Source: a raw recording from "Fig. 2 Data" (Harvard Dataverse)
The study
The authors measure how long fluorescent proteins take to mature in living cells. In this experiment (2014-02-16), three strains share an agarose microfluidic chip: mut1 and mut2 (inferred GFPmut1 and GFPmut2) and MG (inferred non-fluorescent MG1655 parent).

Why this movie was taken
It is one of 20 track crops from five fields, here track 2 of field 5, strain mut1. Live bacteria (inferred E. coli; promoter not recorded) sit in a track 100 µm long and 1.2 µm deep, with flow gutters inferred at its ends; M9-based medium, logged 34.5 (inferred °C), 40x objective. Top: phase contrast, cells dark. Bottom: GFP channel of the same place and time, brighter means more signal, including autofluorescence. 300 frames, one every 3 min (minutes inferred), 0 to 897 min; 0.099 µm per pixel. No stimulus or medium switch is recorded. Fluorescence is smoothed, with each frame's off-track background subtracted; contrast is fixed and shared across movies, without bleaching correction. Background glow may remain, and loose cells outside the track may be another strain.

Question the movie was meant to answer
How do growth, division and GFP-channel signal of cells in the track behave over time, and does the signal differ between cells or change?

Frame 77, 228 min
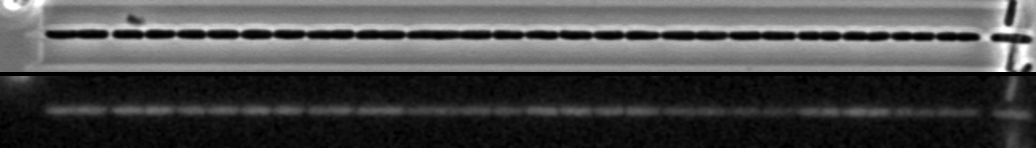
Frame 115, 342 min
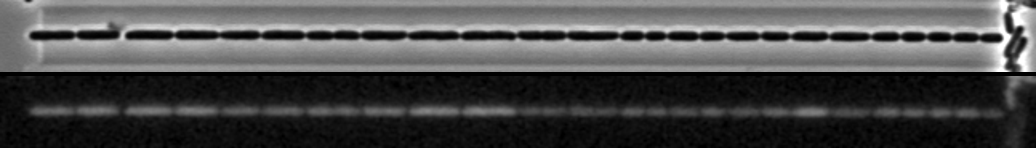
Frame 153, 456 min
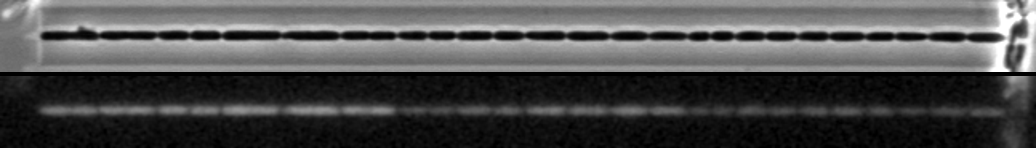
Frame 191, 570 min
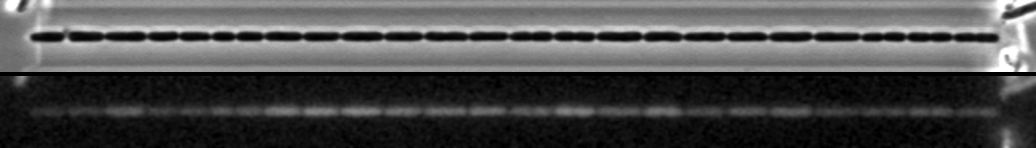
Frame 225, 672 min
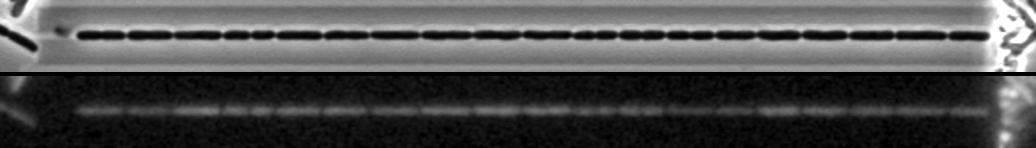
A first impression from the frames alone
One rod founds a GFP-bright clan whose contrast grows over more than three generations. Seen: by 450 min a single bright rod has become a run of about ten rods. The run lengthens about ten-fold while its contrast against other cells rises from about 1.4 to 1.9, and its border with dim cells stays sharp. Established: GFP is stable, so a one-time excess would be diluted about ten-fold by that much growth. Inference: synthesis itself stayed raised and was inherited. Possible causes are a promoter or regulator state, plasmid copy number, or a mutation. Maturation cannot explain it, because the difference outlasts any plausible maturation delay and these are the same protein and medium. The clan was exported, so whether it would ever have reverted is unknown.

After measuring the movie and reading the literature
A bright bacterial family that stayed bright, mostly
One bacterium began making more green protein than its sister, and its family kept doing so through a tenfold expansion, although two of the twelve descendants fell back to ordinary brightness; the cause is untested, and chance, partly inherited fluctuation is the likeliest explanation.

What cannot be settled comes first: the cause is untested. Separating copy number, global expression and promoter state needs a second reporter or sequencing, and a simple noise model, the one quantitative test of my preferred reading, fitted only in part.

The bright run is real and is one family. Two ways of following the rods agree that a single rod at frame 115 became twelve by frame 151, lengthening tenfold in 108 min. Its brightness relative to the rest of the track, after removing autofluorescence, went from 1.45 to 1.8 within five frames, dipped to 1.5 and ended at 1.83; sharing out the founder's excess would have left about 1.05.

The sharp edge is a sister split. Founder and dim right neighbour were born at frames 101-103 equally bright; within about 12 frames one had risen and the other fallen. Their families then elongated equally fast, yet one made 21.9 and the other 12.8 counts of GFP per pixel of length per frame. Higher synthesis is shown, for this one clan. Position and focus are unlikely, since the sister family passed the same places; blur or summing could not make a border that tracks a septum.

The clan was not uniform. Ten of twelve rods stayed at 400-540 counts and two fell to about the track average. That makes mutation very unlikely and answers the reader's doubt about reversion. A cousin lineage brightened at the same time and faded.

Bright clans are visible in 4 of 4 other GFP movies; ones this persistent in 2 of 4, and as bright at the end in 1 of 4. The no-GFP control offered only 5 founders, too few to show absence. In this movie brightness is remembered little longer than dilution requires (0.63, 0.28, 0.10 after about one, two and three generations). Against a pure noise reading, a model with memory close to that gives clans this bright and persistent from only 0.1-3% of bright founders, against 2 of 14 overlapping entries here (both this clan) and 4 of 80 overall. It also gives too little sister likeness, 0.10-0.26 against 0.32-0.70. I therefore hold ordinary fluctuation at 65%, and leave unequal partition and a slower inherited state open. Sisters usually deviate together, which makes unequal partition unusual but does not exclude it for one event.

The source paper could not be opened. The nearest known paper shows contiguous sub-lineages of shared reporter level in linear E. coli microcolonies (PMC10359894); another shows sisters' GFP diverging within about two generations (PMC7932692). What remains new is this example, not the kind of behaviour.

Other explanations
1. Unequal partition at the founding division, such as reporter copy number (about 18%). For: equal sisters moved in opposite directions within a cycle. Against: across 854 sister pairs in five GFP movies residuals correlate positively (0.67, 0.64, 0.70, 0.64, 0.32), more than adjacent cells of any relation (0.12-0.22), so opposite movement is not the rule. The founder's own split was missed by that automatic list. Copy number and gene location are unrecorded: untestable here.
2. A slower heritable expression state (about 15%). For: ten of twelve rods high after 3.3 doublings; the short-memory model makes this rare and underpredicts sister likeness. Against: two of twelve reverted, and the population slopes fall near to dilution.
3. Mutation (about 1%). Against: reversion inside the clan.
4. Old GFP diluting without extra synthesis: rejected (predicts 1.05, observed 1.83).
5. Slower growth concentrating GFP: rejected against the sister clan over frames 115-150; in the first 7 frames the founder did elongate more slowly (0.052 vs 0.073), which could add to the initial rise.
6. Focus, illumination, background, autofluorescence (about 1%): checks.
7. Maturation delay: unlikely from the duration; inferred, not measured.

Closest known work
Nearest: PMC10359894 (passages read). E. coli in linear microcolonies in agar grooves, author group including P. Cluzel; contiguous sub-lineages share YFP level and persist several generations, with several-fold differences even between siblings. Same: geometry, contiguous clans, partial switching. Differs: mar promoter on a low-copy plasmid with inducer, colonies from one cell, effect strongest at intermediate inducer. Left as new: only this instance, in a GFPmut1 strain with no recorded inducer.
PMC7932692 (passages read): sister E. coli followed side by side; GFP from a constitutive plasmid promoter starts equal and diverges within about two generations. Differs: pair statistics, no expanding clan.
PMC13716390 (passages read): MG1655 mother machine; growth factors inherited across division, constitutive reporters included. Differs: about growth-expression coupling.
PMC5587725 (passages read): lineage-to-lineage differences in E. coli RNA production. Differs: single-RNA counts, induced promoters.

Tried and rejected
Needed tests that cannot be run here: two-colour constitutive reporter, copy-number measurement, sequencing.
Test that came out against my reading: the one-timescale noise model underpredicts sister correlation and rarely gives a clan this bright and persistent.
The earlier figures '7-21% persistent, 0-5% ending at 1.7x' came from a check settings picked by eye; a check gives the joint rates.
The time-median profile used as a flat field distorted values near track ends; interior values were used and a check is unflattened. The phase kymograph in a check used a wrong row and was discarded. Full-movie matching labelled a neighbouring division near frame 102; the founder's split was back-tracked and checked by eye. Narrow neighbours (x 619-725 at frame 115) seemed to elongate slowly in both trackers; not pursued.

